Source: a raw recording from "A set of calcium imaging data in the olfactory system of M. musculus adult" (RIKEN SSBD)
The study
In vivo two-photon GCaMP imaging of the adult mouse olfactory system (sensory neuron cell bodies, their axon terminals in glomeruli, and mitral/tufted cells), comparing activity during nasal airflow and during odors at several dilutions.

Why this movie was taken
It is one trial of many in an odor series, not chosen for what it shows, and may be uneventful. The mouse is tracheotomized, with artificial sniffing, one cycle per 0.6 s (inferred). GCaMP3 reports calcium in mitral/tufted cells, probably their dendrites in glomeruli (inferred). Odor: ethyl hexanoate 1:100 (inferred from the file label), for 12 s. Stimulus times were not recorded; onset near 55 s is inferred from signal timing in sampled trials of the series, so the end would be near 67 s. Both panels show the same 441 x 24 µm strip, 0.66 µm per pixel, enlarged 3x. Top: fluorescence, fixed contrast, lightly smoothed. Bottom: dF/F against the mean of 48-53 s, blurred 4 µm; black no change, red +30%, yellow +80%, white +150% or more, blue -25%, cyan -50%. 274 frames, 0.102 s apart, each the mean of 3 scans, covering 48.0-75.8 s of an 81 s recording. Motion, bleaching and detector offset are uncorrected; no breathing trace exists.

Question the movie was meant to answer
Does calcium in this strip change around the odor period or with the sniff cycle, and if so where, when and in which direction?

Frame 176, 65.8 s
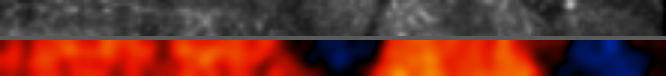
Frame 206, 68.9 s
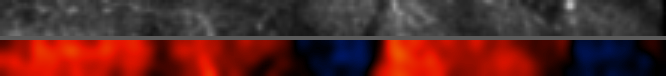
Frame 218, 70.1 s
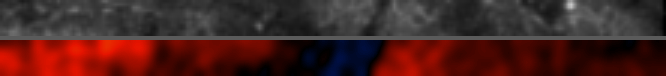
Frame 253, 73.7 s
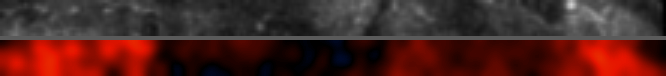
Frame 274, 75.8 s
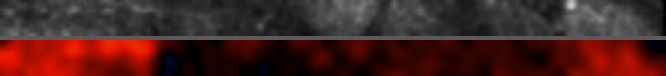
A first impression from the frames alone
A suppressed glomerulus rebounds into a growing train of sniff-paced pulses after odor. Frames and notes: from about -8 to -11% near odor end, the patch produces peaks of about +10% (70.0 s), +20% (70.5 s), +28% (71.1 s) and +32% (71.7 s), then a plateau that begins to fade after 74.7 s. Growth over several sniffs, overshooting the pre-odor level, is more than relief of suppression. The middle patch, also suppressed, only returns to baseline, so rebound is not an automatic result of suppression. Inference: the trace may reflect recovering sensory axons re-excited by falling residual odor as concentration passes back through their effective range, rebound excitability, or lost inhibition. The first idea makes a clear prediction: a weaker dilution should drive this patch steadily.

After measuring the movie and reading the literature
Silenced smell unit pulses again after odor ends
In four of four trials in one imaged strip of mouse olfactory bulb, a unit that responded strongly and then went quiet during a strong smell began pulsing with each sniff about two seconds after the smell is thought to end, above its starting level and at roughly the opposite point of the sniff from before, for a reason not yet tested.

What cannot be tested comes first. All four available movies are repeats of the same odor, dilution and strip. There is no blank, weaker dilution, odor monitor or sensory-terminal movie, and odor times are inferred. The cause therefore stays open.

What is seen, in 4 of 4 trials: the end patch responds strongly to ethyl hexanoate, collapses within a few seconds, and nearly loses its sniff rhythm (8.4% before odor, 1.9% at 63-67 s). Its mean falls below the pre-odor level, clearly in trials 13 and 11, weakly in 12 and 14. It crosses baseline again at 68.9-69.4 s and builds over 4-5 sniffs to a plateau. In this movie peaks run +6, +20, +43, +56, +65%. The reader's times are right; my percentages are double through scaling. The low points of the plateau stay 35-41% above baseline, so 'a rhythm on a raised plateau' is more accurate than 'a train of pulses'. Fading after 74.7 s is clear only in trial 13.

This is not explained by drift. The rebound map matches the onset map (r 0.86-0.91).

The middle patch does not show that rebound is absent after suppression: its rhythm also vanishes and returns later, at 4-5%. Overshoot of its mean is not established.

The end patch's rhythm runs 20-46 degrees from the left patch before odor, but about 140-155 degrees on the other side in the rebound, in 4 of 4 trials. Motion regression and dark-gap subtraction leave this unchanged, and the direct correlation changes sign. So it is not simply the pre-odor airflow rhythm returning. Against a purely local reading, the dark gap carries a much weaker rhythm that also inverts, and the left patch's own phase drifts by up to about 60 degrees. The end patch was already inverted at 57-59.5 s, so the inversion belongs to its odor response as well as its rebound. A, B and C change phase at odor end, but their pre-odor phase is too weak after gap subtraction to call that a reversal of baseline.

I lean to residual odor passing back through the range of sensitive axons (about 45%, inferred), barely ahead of circuit rebound or fading inhibition (about 40%). The fall of B and C as the end patch rises, and the symmetric rhythm, suit the second equally well.

The source paper was not found or readable. The nearest paper opened, PMC13066794, already reports rebound excitation of suppressed mouse glomeruli. What is left as new is the near-opposite sniff phase of the rebound in one glomerulus, within a limited search.

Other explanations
1. Circuit rebound or fading inhibition, about 40%. For: B and C fall at 68.5-70 s as the end patch rises; rebound after suppression is published (PMC13066794, PMC3578271); the symmetric rhythm on a raised plateau cannot be told from inhalation-locked dips. Against: the rise takes about 3 s, slow unless inhibition itself fades slowly.
2. Overshoot of the returning airflow (mechanical) response, about 8%. For: a sniff rhythm exists before odor. Against: near-opposite phase in 4 of 4 trials.
3. Motion, focus, bleaching, shared background or blood-flow artefact, about 3% for the rebound. Against: map match, repeats, survival of motion regression and gap subtraction. For: weak shared rhythm in the gap.
4. Unrecorded change of delivery or pump, about 4%. Against: sniff rate stays 1.65-1.67 Hz. It cannot be excluded because delivery was not recorded.

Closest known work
Nearest: PMC13066794 (opened by keyword passages): two-photon GCaMP6f of mitral/tufted glomerular dendrites in mice, 5 s odors checked by photoionization detector; anticorrelated OFF responses last seconds, and the discussion names rebound excitation of glomeruli after suppression during odor. What is left as new: onset excitation, collapse, then rebound in the same glomerulus with near-opposite sniff phase; none of this appeared in the passages read, but I did not read the whole paper.
PMC3578271 (opened): juxtaglomerular OFF cells, and rebound spiking above baseline in 4 of 7 odor-inhibited cells; interneurons, not mitral/tufted tufts.
PMC11908152 (opened): mitral/tufted glomeruli with increasing-then-decreasing concentration responses, attributed to inhibition; amplitude, not offset, in the passages read.
PMC6045664 (opened): proposed sodium-channel inactivation at high odor; sensory axons.
PMC6397952 (opened): mitral/tufted cells selective for concentration decrements; spikes, concentration steps.
PMC3610170 (opened): apparent offset responses from sniff bursts in awake mice; sniff rate is fixed here.
PMC4585128 (opened, no keyword match): habituation and reduced peripheral input, abstract only.

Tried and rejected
Motion: regression on frame shifts leaves the inversion. Shared background: dark-gap subtraction leaves it. Clock error: rejected, because phases are compared between patches at the same instant and by direct correlation. Sniff-rate change: rejected.
Narrowed: I dropped the claim that all patches flip relative to their pre-odor phase. After gap subtraction, B and C have no reliable pre-odor phase; what holds in A, B and C in 4 of 4 trials is a change between odor (about -38 to +11 deg) and after odor (roughly opposite to left), at small amplitude. The left reference is not perfectly fixed: its own phase drifts by up to about 60 deg within a trial, less than the inversion. The phase at the onset peak (55.3-57 s) is inconsistent across trials and not used.
Not used: bright spot as a control (it follows the patch); the 2-s-mean SD for the middle patch in a check (includes onset frames).
Projection and excerpting: each frame averages 3 scans, giving about six frames per sniff, enough for phase at 1.66 Hz but blunting pulse shape; the dF/F panel's baseline choice cannot make a late rise seen in raw fluorescence; a single optical plane could hide axial movement, but the map match argues against it; the excerpt stops at 75.8 s, so the end of the rebound is not seen.

